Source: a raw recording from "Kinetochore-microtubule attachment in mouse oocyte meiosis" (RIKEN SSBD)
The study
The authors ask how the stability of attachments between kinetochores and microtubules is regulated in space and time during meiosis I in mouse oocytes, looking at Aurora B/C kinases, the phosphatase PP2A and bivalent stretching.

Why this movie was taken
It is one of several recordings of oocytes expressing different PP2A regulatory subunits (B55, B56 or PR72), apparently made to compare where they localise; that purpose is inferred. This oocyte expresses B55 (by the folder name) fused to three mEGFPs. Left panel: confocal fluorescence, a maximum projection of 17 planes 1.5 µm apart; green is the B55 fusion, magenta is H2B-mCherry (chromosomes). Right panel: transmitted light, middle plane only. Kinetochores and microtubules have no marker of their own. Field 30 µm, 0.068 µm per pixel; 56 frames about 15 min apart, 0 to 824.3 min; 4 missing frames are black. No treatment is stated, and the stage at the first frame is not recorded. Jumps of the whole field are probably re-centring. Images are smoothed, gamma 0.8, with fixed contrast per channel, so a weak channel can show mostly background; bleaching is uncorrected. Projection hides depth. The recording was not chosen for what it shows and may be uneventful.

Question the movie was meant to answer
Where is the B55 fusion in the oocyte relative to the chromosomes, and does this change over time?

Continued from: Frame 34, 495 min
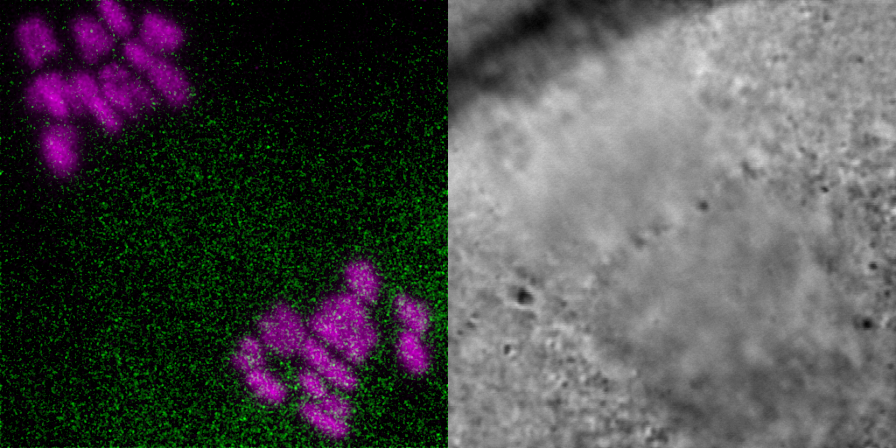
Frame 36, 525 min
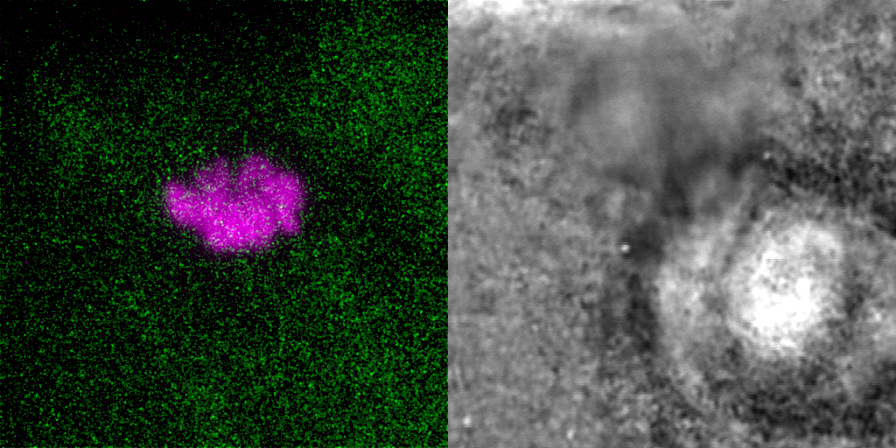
The oocyte completes the visible part of cytokinesis I: by 510 min paired, closely apposed cell borders run between the two chromosome sets, now about 25 µm apart. The smooth, organelle-poor cell holding the outer set is presumably the first polar body, and the granular cell is the oocyte. An actomyosin ring normally drives this ingression, here within 15 min of no visible furrow; abscission cannot be judged.

Each set has become a ring of crowded chromosomes, 9-12 µm wide, possibly arranged around remaining spindle microtubules. By 525 min only one set is in view, probably the oocyte's, and it has closed into a lobed mass about 9 by 6 µm. This late clustering suits telophase I. No nuclear envelope is evident; mouse oocytes normally proceed directly to meiosis II.

B55 fills both daughters at 510 min, so its near absence around the outer set at 495 min was not exclusion from the future polar body. It shows no clear enrichment on chromatin or at the division site.

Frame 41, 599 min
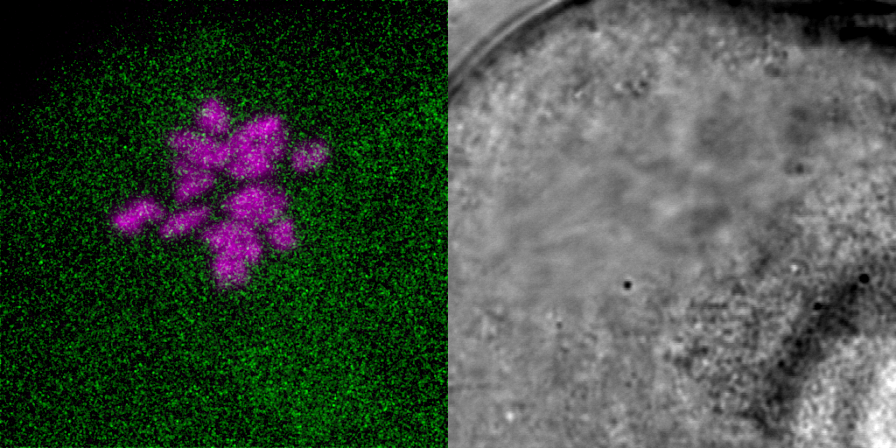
The oocyte goes directly into meiosis II without an apparent nucleus, and its clustered chromosomes open out again. Between 525 and 570 min the lobed mass first becomes a crescent, then a band lengthening from about 10 to 15 µm; by 585 min it breaks into a broken ring, and by 599 min into about ten resolvable bodies across 14 µm. The band therefore was not a stable metaphase II plate; it was probably the telophase disc seen edge-on. In other mouse oocytes a pause of about 40 min, interkinesis, separates the divisions before the chromosomes individualise again [PMC6680117], which fits this slow loosening and faster scattering. Each body is presumably a dyad: two sister chromatids joined at the centromere. New microtubule contacts probably spread them.

The chromosomes also end farther from a round, refractile droplet, from about 9 to over 20 µm. It lies inside the granular oocyte, on the side away from the nearby cortex, so it is not the polar body; it is probably oil left by injection. The chromosomes thus lie closer to the cortex, and a smooth, faintly streaked zone around them may be a forming spindle.

B55 remains diffuse, without chromosome or centromere-like enrichment. Its cytoplasmic signal begins to rise by 599 min, as this change of position and view occurs.

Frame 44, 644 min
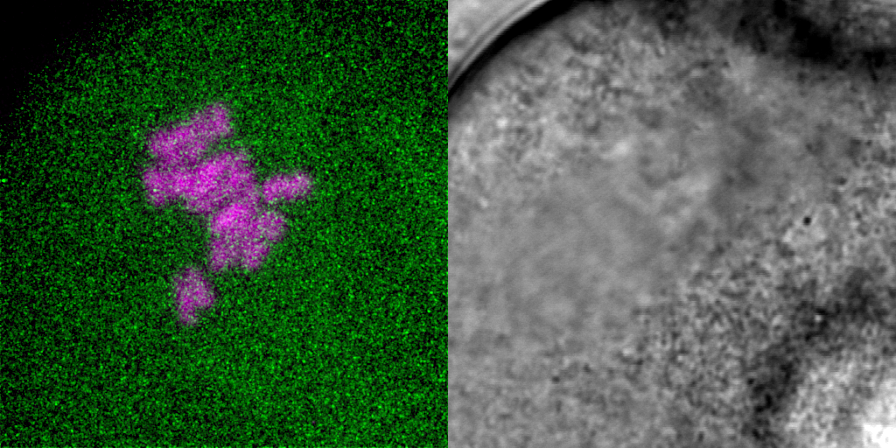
The oocyte is now in early prometaphase II, and its presumed dyads begin gathering into a band. The scattered group of 599 min, about 14 µm wide, draws in to 10-12 µm at 614 min, when the flanking bodies have joined their neighbours. It is still an open ring then, but by 629 min the ring has filled into two rough columns, and by 644 min these form an irregular band about 15 µm long. Several bodies lie nearly parallel, roughly across the band, as expected if sister kinetochores are engaging opposite poles of a new spindle.

Gathering is incomplete and partly reversible: at 644 min one body lies about 4-5 µm beyond its neighbours at one end and another projects from the side, probably with attachments still being corrected. The smooth, organelle-poor zone persists, but its streaks are no clearer, so the spindle axis is uncertain.

B55 signal around the chromosomes rises by more than half in these 45 min. H2B-mCherry brightens too, so a shallower view or a clearer light path is likely to contribute; new protein cannot be excluded. There is no chromosome or centromere-like enrichment.

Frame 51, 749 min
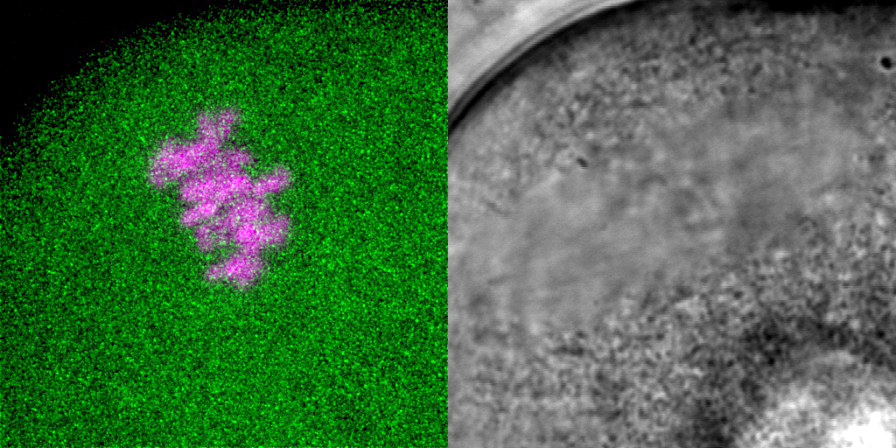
The oocyte is now in late prometaphase II, assembling a metaphase II plate. The end body that stood apart at 644 min rejoins its neighbours by 659 min, just as the side body detaches; that one stays out at 674 min and is back in the band by 689 min. At 689 min slender bodies lie in parallel across the band, as expected if sister kinetochores pull toward opposite poles. The band then packs into a ragged plate about 12 µm long and 6-7 µm wide. This took about 100 minutes, whereas the meiosis I band was still loose after six hours.

The organelle-poor zone, uncertain at 644 min, is now a clear elongated region crossed by the band. Its faint lengthwise streaks suggest a spindle lying roughly parallel to the nearby cortex, as is typical of mouse metaphase II.

B55 signal rises gradually across the cytoplasm, perhaps through continued expression or a change in depth, but shows no chromosome or centromere-like enrichment.

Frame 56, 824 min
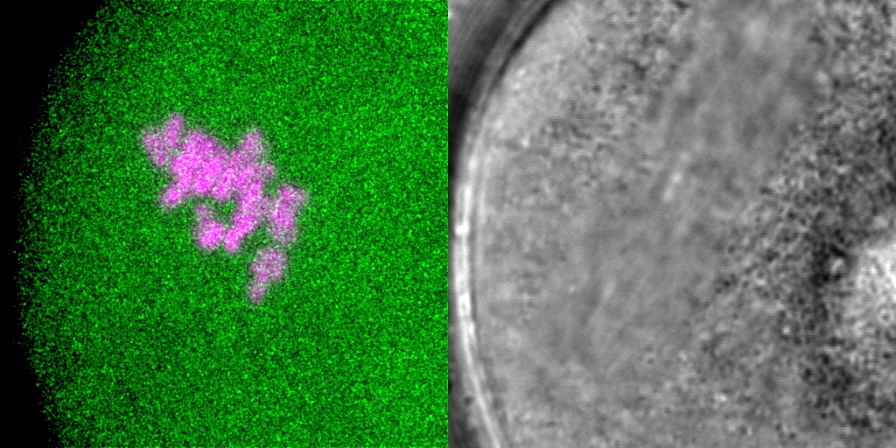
The oocyte's metaphase II alignment proves reversible: its dyads form a better plate, then loosen again without separating into two sets. Gaps open through the ragged plate at 764 min, but by 779-794 min slender bodies lie parallel across a band about 12 µm long and 5-6 µm wide, as expected for sister kinetochores pulled toward opposite poles. By 809 min one end body stands about 4 µm from its neighbour, and by 824 min the band has opened around a small gap. Some attachments may still be changing, although in other mouse oocytes they become stable at the end of prometaphase II [PMC6680117]. The organelle-poor spindle zone and nearby cortex also rotate in view, so spindle tilt could exaggerate the loosening.

With no anaphase II visible, the cell could be nearing the usual metaphase II arrest, where Emi2 restrains APC/C, but this movie cannot establish it.

B55 remains diffuse while its overall signal keeps rising modestly. Across both divisions its distribution changed clearly at germinal vesicle breakdown and, later in meiosis I, by dimming in the presumed spindle zone; no chromosome or centromere-like recruitment was detectable, though weak binding could be missed.

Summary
The oocyte divides by using microtubule pull, resisted by chiasmata, to orient its bivalents before separating homologues. It starts in prophase I with an intact germinal vesicle; breakdown falls between 15 and 60 min, and chromatin condenses into bivalents by 90-150 min. They form a transient ring at 150 min, then from about 195 min increasingly align lengthwise along one diagonal, as expected for bipolar tension. Their spread along this presumed spindle axis shrinks from about 20 to 13 µm by 255 min, then wavers as bivalents keep changing places, probably because attachments are still being corrected; they form only a loose band by 435 min. Between 480 and 495 min the homologues separate along that axis, and cell borders divide oocyte from presumed polar body by 510 min. The oocyte's chromosomes cluster at 525 min, scatter by 599 min without a visible nucleus, and pack into a ragged metaphase II plate by 749 min. This tightens by 794 min, then loosens by 824 min without anaphase II. Microtubules and kinetochores are inferred throughout.

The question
B55 is cytoplasmic and largely excluded from the germinal vesicle at 0 min. Once the envelope breaks down it fills the former nuclear space (60 min), then stays diffuse through both divisions. It shows no detectable enrichment on chromosomes or at centromere-like spots, whether bivalents are scattered (195 min), elongated (285 min), separating (495 min) or in meiosis II (824 min). From about 345-375 min it is dimmer in the organelle-poor zone, probably through partial spindle exclusion. Its overall level also changes, fading through meiosis I and rising after about 585 min. In two B56 recordings from the same dataset the tips of stretched bivalents do brighten, so recruitment of that strength should have been visible here. Weaker or brief binding could be lost in noise, projection or 15 min gaps, especially late in meiosis I when the signal is lowest. Antibody staining of endogenous B55α also found it spread through the oocyte after breakdown, but mainly nuclear before it [PMC5432312], unlike this fusion. One oocyte expressing a tagged, probably exogenous subunit cannot establish where endogenous B55 acts.

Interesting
First, the oocyte enters anaphase I from a loose band. Its spindle checkpoint may be satisfied by attachment or tension without tight alignment. The loose band is fairly certain, though tilt may exaggerate it; the mechanism is speculative. Imaging Mad2 with kinetochore and microtubule markers, with and without Mps1 inhibition, would test it.

Second, chromosomes gather faster in meiosis II, in about 100 minutes versus over six hours for a loose band in meiosis I. Other mouse oocytes show the same direction, about 70 min against roughly 4 h [PMC6680117]. Dyads may find correct attachments more readily, or meiosis II spindles may become bipolar sooner; the cause is unknown here. Tracking kinetochores and spindle poles in many oocytes would separate these.

Third, cytoplasmic B55 signal falls to well under half between 90 and 435 min while H2B-mCherry barely changes, then climbs above its starting level by 824 min. Two other B55 oocytes also fade in meiosis I, but neither recovers across the field like this, so the fall may be general (bleaching or turnover), whereas the rise may reflect this cell's changed position and depth. I am confident of the brightness, not of protein abundance. Compare 3mEGFP alone at matched depth, block translation, and blot endogenous B55.

